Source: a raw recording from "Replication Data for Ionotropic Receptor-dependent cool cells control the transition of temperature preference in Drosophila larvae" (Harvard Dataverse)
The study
The authors ask how cool sensing relates to temperature preference at different larval stages in Drosophila. They study the dorsal organ cool cells (DOCCs), three sensory neurons per side of the head, each with a dendrite bulb, using behaviour, optogenetics, immunostaining and calcium imaging.

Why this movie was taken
It is one of 21 confocal recordings made to follow DOCC calcium at 72 and 120 h after egg laying under the same type of temperature stimulus. This larva is 120 h (late third instar), alive, held in PBS between slide and coverslip. Ir21a-Gal4;UAS-GCaMP6m labels the DOCCs; not all need be in view. Grey is GCaMP6m fluorescence (brighter with more calcium) plus background, probably cuticle or tissue autofluorescence. Single panel, 25x, 0.298 µm per pixel; 87 frames, 2.46 s apart, 0 to 211.7 s. Nominal protocol: about 26 °C for 30 s, then cooling towards 14 °C at 30-60, 90-120 and 150-180 s (about frames 13-25, 38-50, 62-74), each followed by 30 s rewarming. The actual temperature trace is unknown and may be offset by several seconds. Each frame is a maximum projection of a z-stack, lightly blurred, with fixed contrast for this movie only. There is no motion correction, so movement or focus shifts can also change brightness.

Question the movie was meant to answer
Does fluorescence in the labelled neurons change during the temperature cycles at this age, and if so when, where and by how much?

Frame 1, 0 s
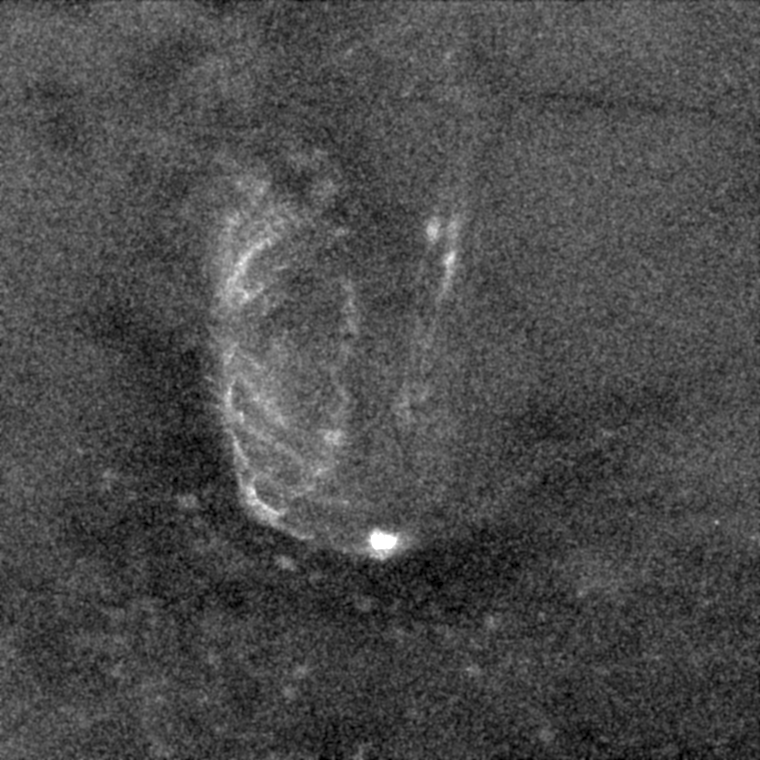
The system is the cool-sensing part of the larval head. On each side, three dorsal organ cool cells sit with their somata in the dorsal organ ganglion, each sending a dendrite forward to a bulb that lies inside the head and an axon back to the brain. In other work, cooling activates these neurons through the ionotropic receptors Ir21a, Ir25a and Ir93a, and warming quiets them [PMC4851551, PMC5052030]. Depolarisation should bring in calcium and brighten GCaMP6m, so the temperature cycles ask whether the cells still respond in a late third instar larva, when preference shifts towards cooler temperatures.

The larva should now be at its warm baseline, nominally 26 °C, where I would expect low DOCC calcium. Yet three soma-like profiles stand out deep in the head: a rounded one, a fainter one beside it and an elongated one just forward of them, with a thin process and a very faint cluster of possible bulbs further forward. The cells may therefore not be fully quiet, perhaps because the head is still settling from a cooler temperature. The ridged, curved outline is probably autofluorescent head cuticle. The intense, saturated spot at the head margin is probably cuticle too, since sensory structures near these neurons autofluoresce in other work [PMC5052030]. One frame cannot separate calcium from steady background; that needs timing against the cooling steps and a comparison with cuticle that cannot report calcium.

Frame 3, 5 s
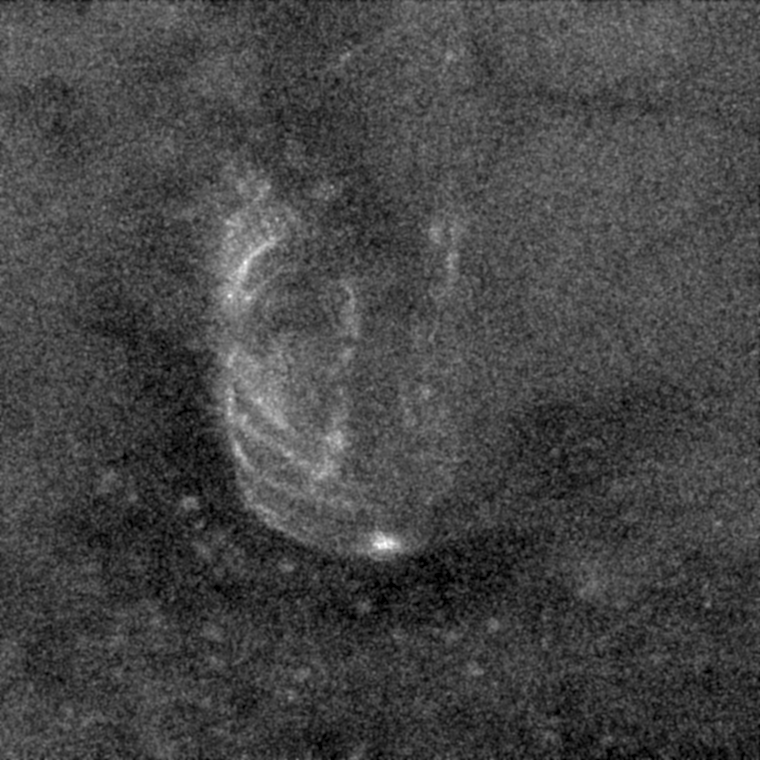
The cool cells are probably losing calcium during the first seconds, as if they had entered the recording partly active and were settling to their warm baseline. All three somata fade together, and by 5 s each has lost about half or more of its brightness above the surrounding tissue. The first soma drops by about 40% already by 2 s, while the intense spot at the head margin and the nearby cuticle corner look unchanged, so a depth shift does not easily explain that first step. In other work warming quiets these cells [PMC4851551], and GCaMP6m can decay within seconds.

Between 2 and 5 s the head also moves slightly in depth: the marginal spot shrinks, and the cuticle loses its bright corner and shows a different set of ridges, which calcium in the neurons cannot explain. A small muscle contraction, or settling under the coverslip, could do this, and it may exaggerate the second part of the neuronal loss. If the cells stay dark when the cuticle returns, calcium would be the better reading.

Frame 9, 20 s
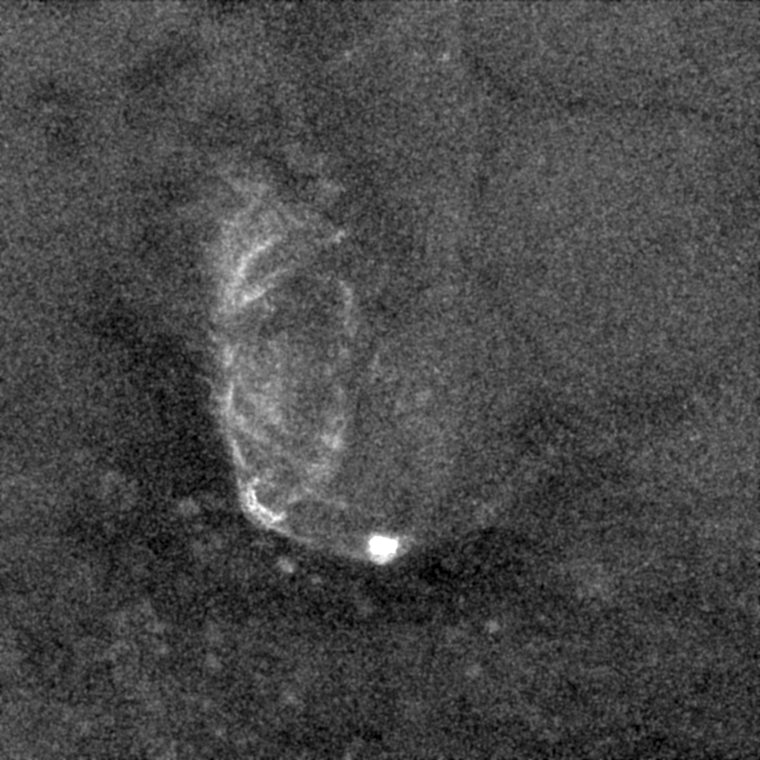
The cool cells reach a quiet warm baseline, most likely because calcium has been cleared. All three somata and the faint bulb cluster continue to fade after 5 s, are close to background by about 10 to 12 s and stay there to 20 s. The cuticle behaves differently: the intense marginal spot is already saturated again by 7 s, and the bright cuticle corner beside it reappears over the same period and is strongest at 20 s. Because the neurons keep dimming while the front of the head returns, one shared shift in depth does not explain their loss.

The head does keep moving a little, and the neighbouring ridges change again between 17 and 20 s. A tilt that lifts the front while lowering the ganglion out of the stack therefore remains possible. However, the smooth and shared decline of all three cells over several seconds looks more like calcium decay than a jump in position. No cell brightens before the nominal cooling step, which gives a low starting point for judging the first response.

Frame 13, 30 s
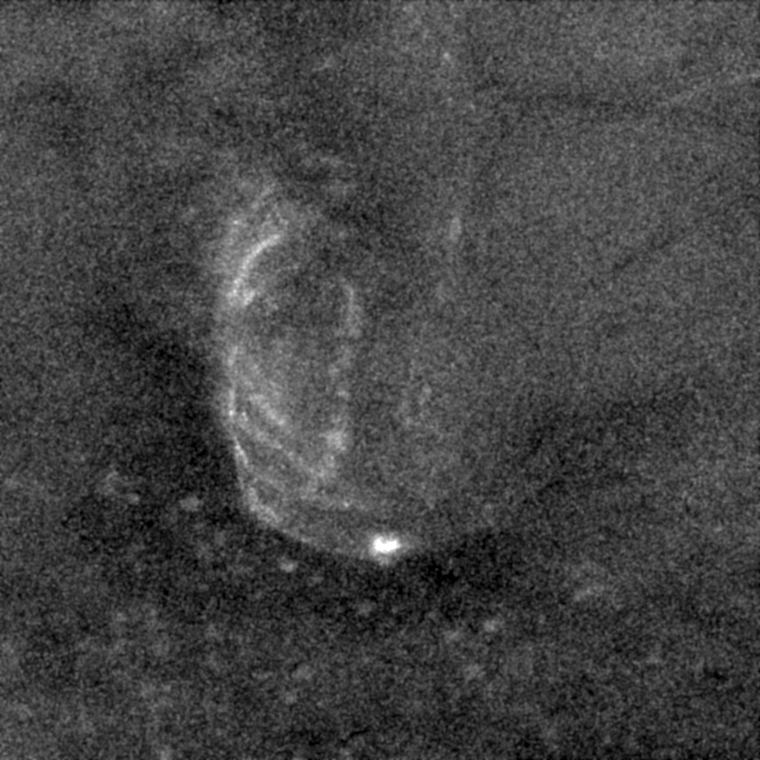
The cool cells are still almost silent at the end of the nominal warm period, with one possible first sign of a response. They stay near background from 20 to 27 s. At 30 s a faint profile emerges deep in the head, where the fainter soma beside the first one was visible at the start. It is not in the place of the elongated soma, which stays dark, as does the first soma. It could be one cell beginning to take up calcium as cooling starts, since 30 s is the nominal onset and the true temperature may be offset.

The head shifts in depth in the same step, so one faint frame cannot settle this. From 22 s the cuticle corner dims gradually, then falls most between 27 and 30 s, when the intense marginal spot also shrinks while staying saturated at its core. A fine, fold-like line appears across the tissue behind, which neuronal calcium cannot explain. Deeper tissue may simply have come into the imaged stack. A rise sustained through cooling while the cuticle holds still would favour calcium.

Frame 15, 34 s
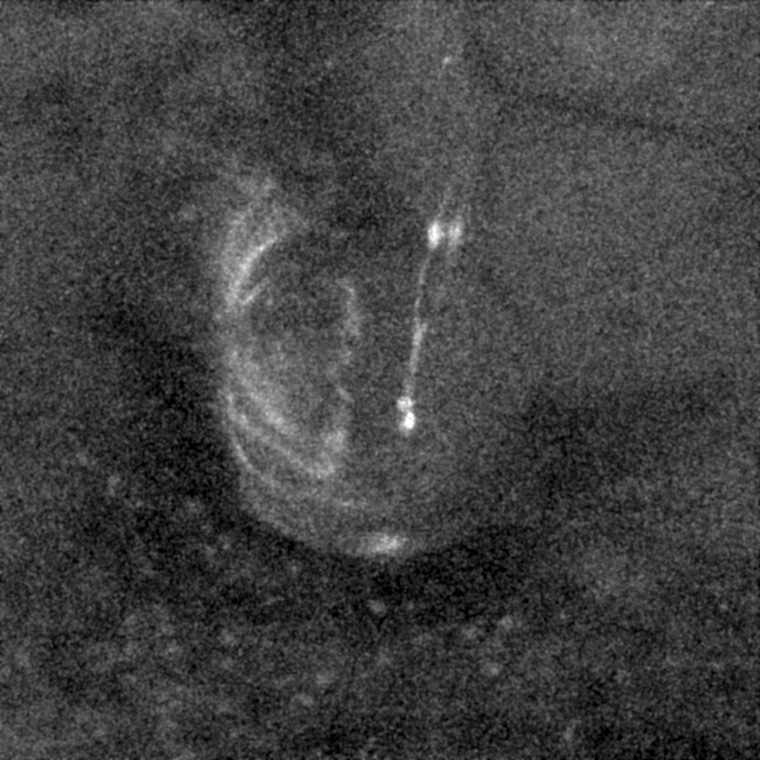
At least two cool cells are probably now responding to cooling with a calcium rise along their whole length. By 32 s, just after nominal cooling onset, GCaMP6m reveals two adjacent somata, a dendrite running forward from them and a bulb at its tip. By 34 s all are brighter, two bulb-like swellings are distinct, and a thin process, probably an axon, extends back from the somata. In other work, the cold receptors are concentrated in the bulb and cooling depolarises it [PMC5052030]; current entering there could depolarise the cell and open voltage-gated calcium channels in the soma. Soma and bulb rise too closely together at 2.46 s sampling to show which leads.

The marginal spot and nearby cuticle still dim and blur, so a depth shift may contribute and the size of the rise is uncertain. However, much of the ridge pattern persists while the neurons brighten selectively, favouring calcium. The marginal spot lies well beyond these bulbs and dims as they brighten, as expected of cuticle rather than a labelled ending.

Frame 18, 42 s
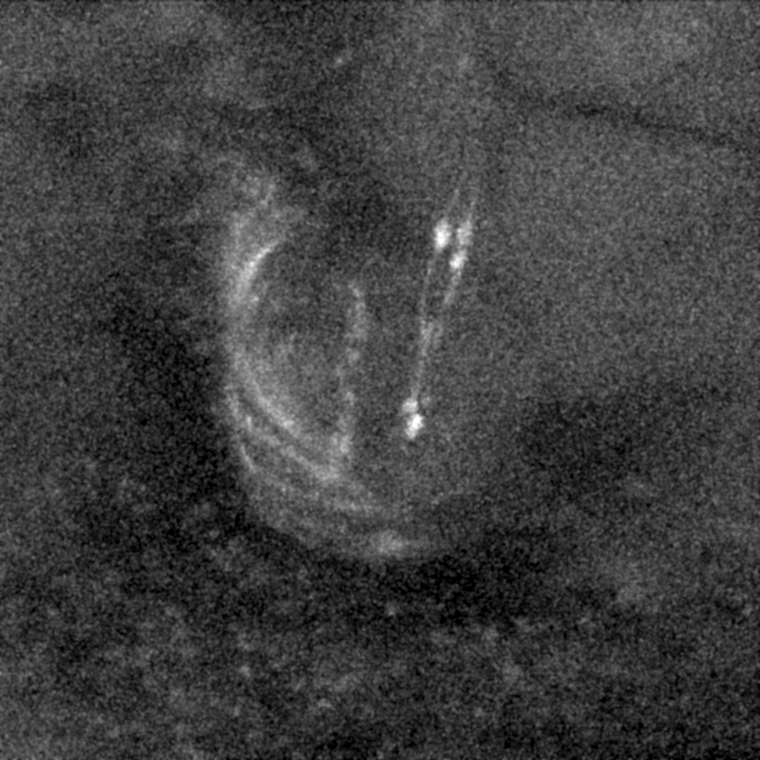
The cool cells stay calcium-loaded through the nominal cooling step, and a third cell joins late, so what looks like the full set on this side is now visible. The first soma and the bulb cluster remain bright from 34 to 42 s, which fits continued receptor current and calcium entry better than a brief onset burst, though saturation in the brightest parts may hide further change. A second dendrite is faint at 37 s and clear by 42 s, and two axon-like processes now extend back from the somata. The third soma, just forward of the second, begins to brighten at 39 s and stands out at 42 s, some 8 s after the first two.

This cell may simply be slower. In other work, two of the three cool cells are A-type and one is B-type; the B-type soma is the most anterior and typically responds later [PMC11459462], which fits the position and delay seen here. Depth could also contribute: the head shifts sideways by about 2 µm between 34 and 42 s, the first dendrite thins as the second emerges, and the marginal cuticle spot keeps fading. One cycle cannot separate a slow cell from a tilt.

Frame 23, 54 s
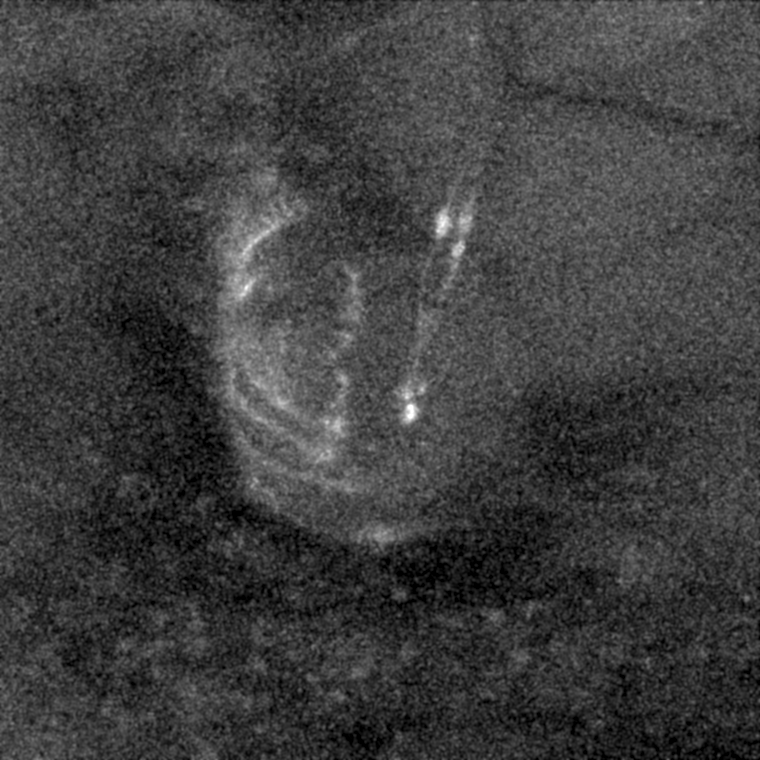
The cool cells keep most of their calcium load late in the nominal cooling step, as expected if receptor current continues while the head is cold. All three somata and the bulb cluster stay well above the surrounding tissue through 54 s. A third, fainter bulb-like swelling separates from the cluster by about 47 s and is still there at 54 s, so three bulbs now match the three somata and support the view that this side's full DOCC set is in view.

The signal does weaken modestly: by 54 s the somata, dendrites and axon-like processes are fainter, while the brightest bulb keeps an intense core. The cells may be adapting as cooling slows, with calcium being pumped out. However, the head shifts slightly backward between 52 and 54 s and the cuticle ridges sharpen or fade differently, so depth could explain much of this dimming. A real switch-off should show as a larger, shared fall during rewarming.

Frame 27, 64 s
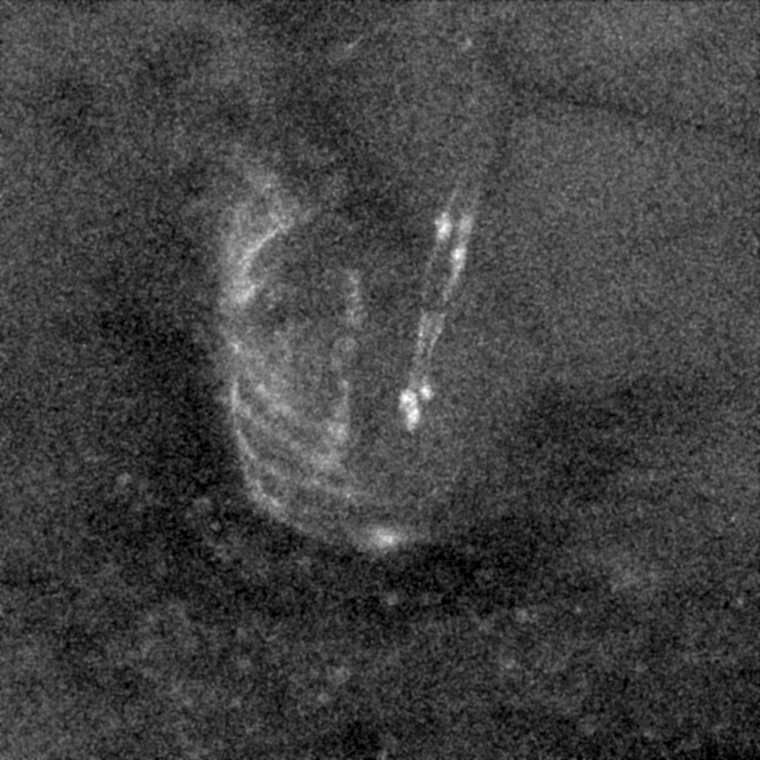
The cool cells still hold raised calcium a few seconds past the nominal end of cooling, with no shared switch-off yet. All three somata remain visible at 64 s: the first is about as bright as at 54 s, and the third is brighter. The two fainter bulbs also brighten from 57 s, with three distinct swellings by 59 to 62 s, and the one farthest back roughly doubles. Both dendrites are again traceable from the somata toward them.

The third soma lies closest to the bulbs, and the bulb farthest back could be its own, so their shared rise may be one slower cell still loading calcium. A head tilt is also likely to contribute, because the marginal cuticle spot brightens steadily over the same seconds, the front edge of the head sharpens, and the other faint bulb brightens too. The dendrites' recovery also makes the dimming I noted at 54 s look more like depth than adaptation.

The head may still be cold if the temperature trace lags, or calcium may not yet have been cleared.

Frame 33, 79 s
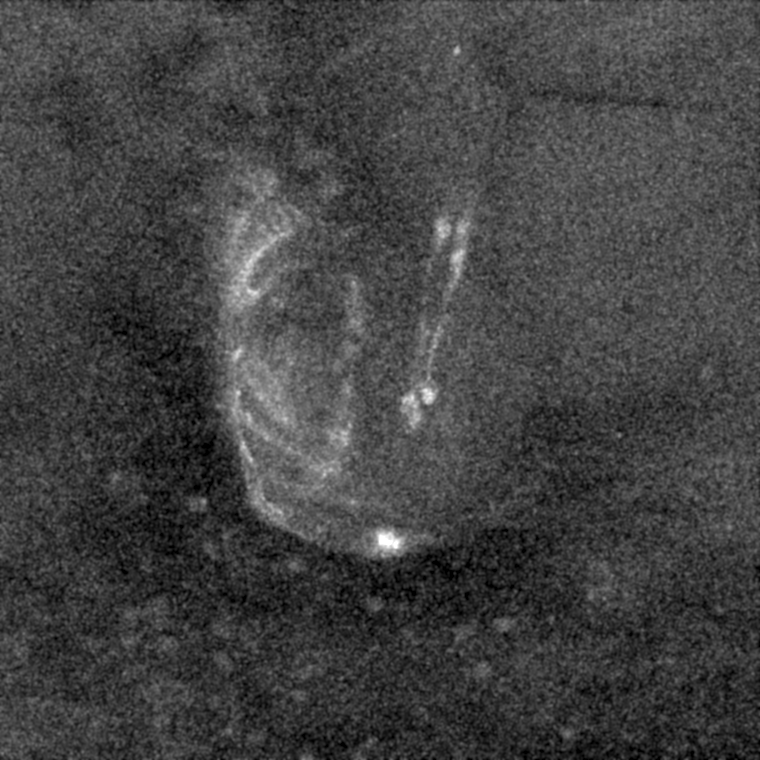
The cool cells are probably beginning to switch off as the head rewarms, with calcium falling gradually rather than collapsing. Their bulbs stay bright to about 69 s, then the front two dim stepwise from 71 to 79 s to roughly half. The first soma loses about a third of its signal by 79 s and the third about a fifth, while the faint second one hardly changes yet. In other work, warming lowers calcium in these cells [PMC4851551]; with less receptor current, pumps would clear the load over seconds. Starting about 10 s after nominal rewarming, the fall fits a lagging temperature trace, though slow clearance could also delay it.

The bulb farthest back fades least and at 79 s is still as bright as at 64 s, with a thin dendrite traceable to it. That cell may clear calcium more slowly, but a tilt keeping it in the stack could do the same. The marginal cuticle spot brightens sharply to 66 s and then stays intense while the front bulbs and first soma dim. Bulbs and margin brightened together around 57 to 62 s and now diverge, which favours a real calcium fall.

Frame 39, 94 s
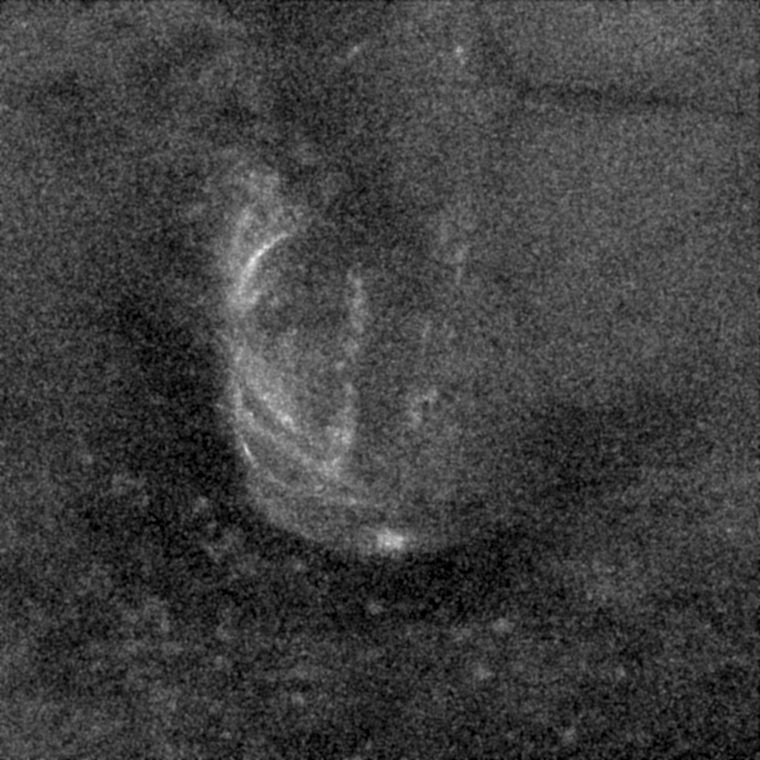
The cool cells complete a shared switch-off late in the nominal rewarming, probably because receptor current has stopped and pumps have cleared most of the calcium. All three bulbs, the somata and the dendrites fade progressively from 79 s and are barely above background by 94 s. They do not fade in step: the first soma falls to half its peak by about 78 s, the third only by about 88 s. The bulb farthest back is also the last distinct one, at 91 s. The third soma and this bulb may belong to one cell that lags but does not stay active.

The fall to 86 s is the better evidence for calcium: the neurons dim while the marginal cuticle spot stays intense and most ridges persist. From 89 s that spot and the front edge of the head also fade, so a depth shift probably exaggerates the final loss.

No new rise follows the nominal second cooling onset at 90 s, whereas the cells were visible within about 2 s of the first. The stimulus may be running late, or depth may be hiding an early response; 94 s is too soon to call it a failure.

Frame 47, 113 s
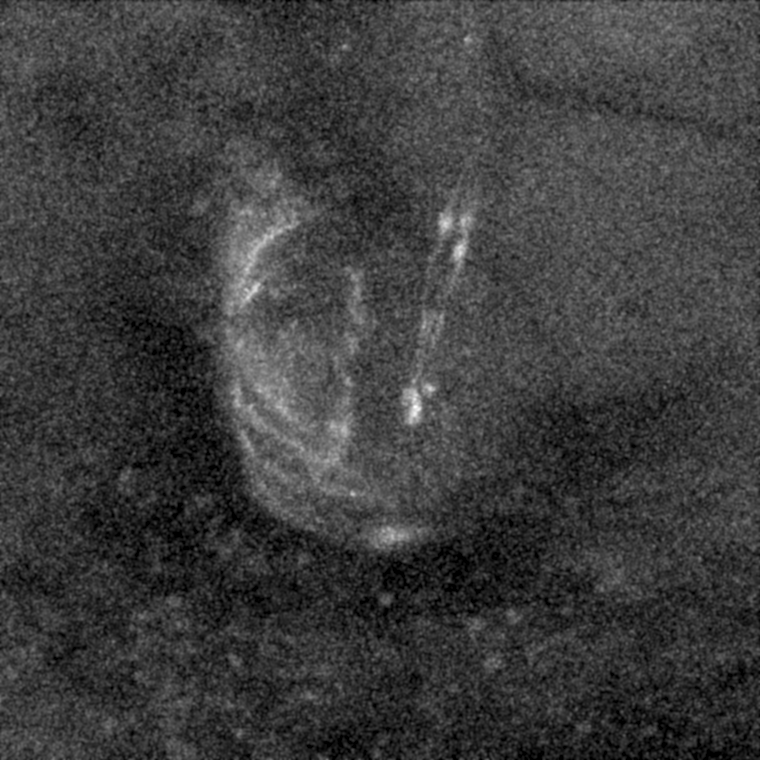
The cool cells respond to cooling a second time, with a shared calcium rise that shows the earlier switch-off was reversible and that they can still signal at this late larval stage. They are still near background at 96 s, but by 101 s all three somata and the bulb cluster have reappeared. By 103 s three bulbs are distinct, and by 106 s both dendrites are traceable. The somata then level off, the first at roughly three-quarters of its earlier plateau, while the main bulbs brighten slightly further and stay high to 113 s, which fits receptor current sustained by continuing cold.

The cuticle ridges largely keep their pattern through the steep rise, and the marginal spot does not brighten with the neurons, so calcium is the better explanation. At 113 s the head jerks backward by nearly 2 µm and the spot blurs, which could affect the plateau.

Onset falls about 6 to 11 s after the nominal step, so the missing rise at 94 s was a delay rather than a failure, from late cooling or less ready cells. The third soma now rises almost together with the first two, but the bulb farthest back is again the weakest.

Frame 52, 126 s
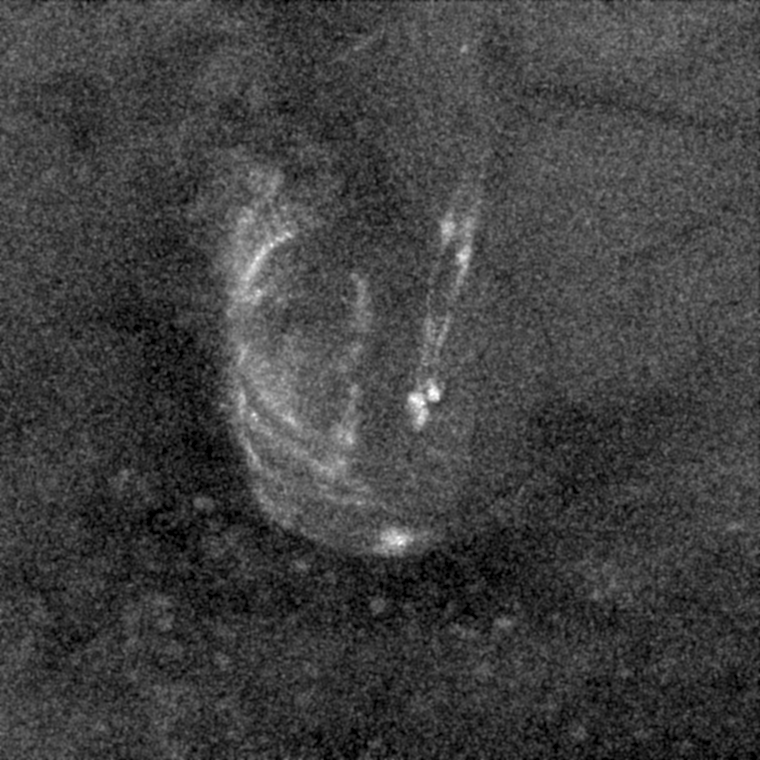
The cool cells hold most of their calcium through the end of the second nominal cooling step, though the first two somata are starting to slip by 126 s. If the head's temperature trails the protocol, continuing receptor current could still be supplying calcium; slow clearance would look similar.

From 121 s the bulb farthest back, the smallest at 113 s, brightens most and nearly doubles, while the third soma holds its level and the first two dim a little by 126 s. If this bulb belongs to the third soma, that cell is still loaded as the others begin to fade, as it was in the first cycle. Both dendrites also become easier to trace after a faint spell at 116 to 118 s. The neighbouring bulb and the marginal cuticle spot brighten from 121 s as well, so a tilt bringing the front back into the stack probably contributes.

Bulbs and margin brightened together at nearly the same phase of the first cycle, so this movement may itself follow temperature.

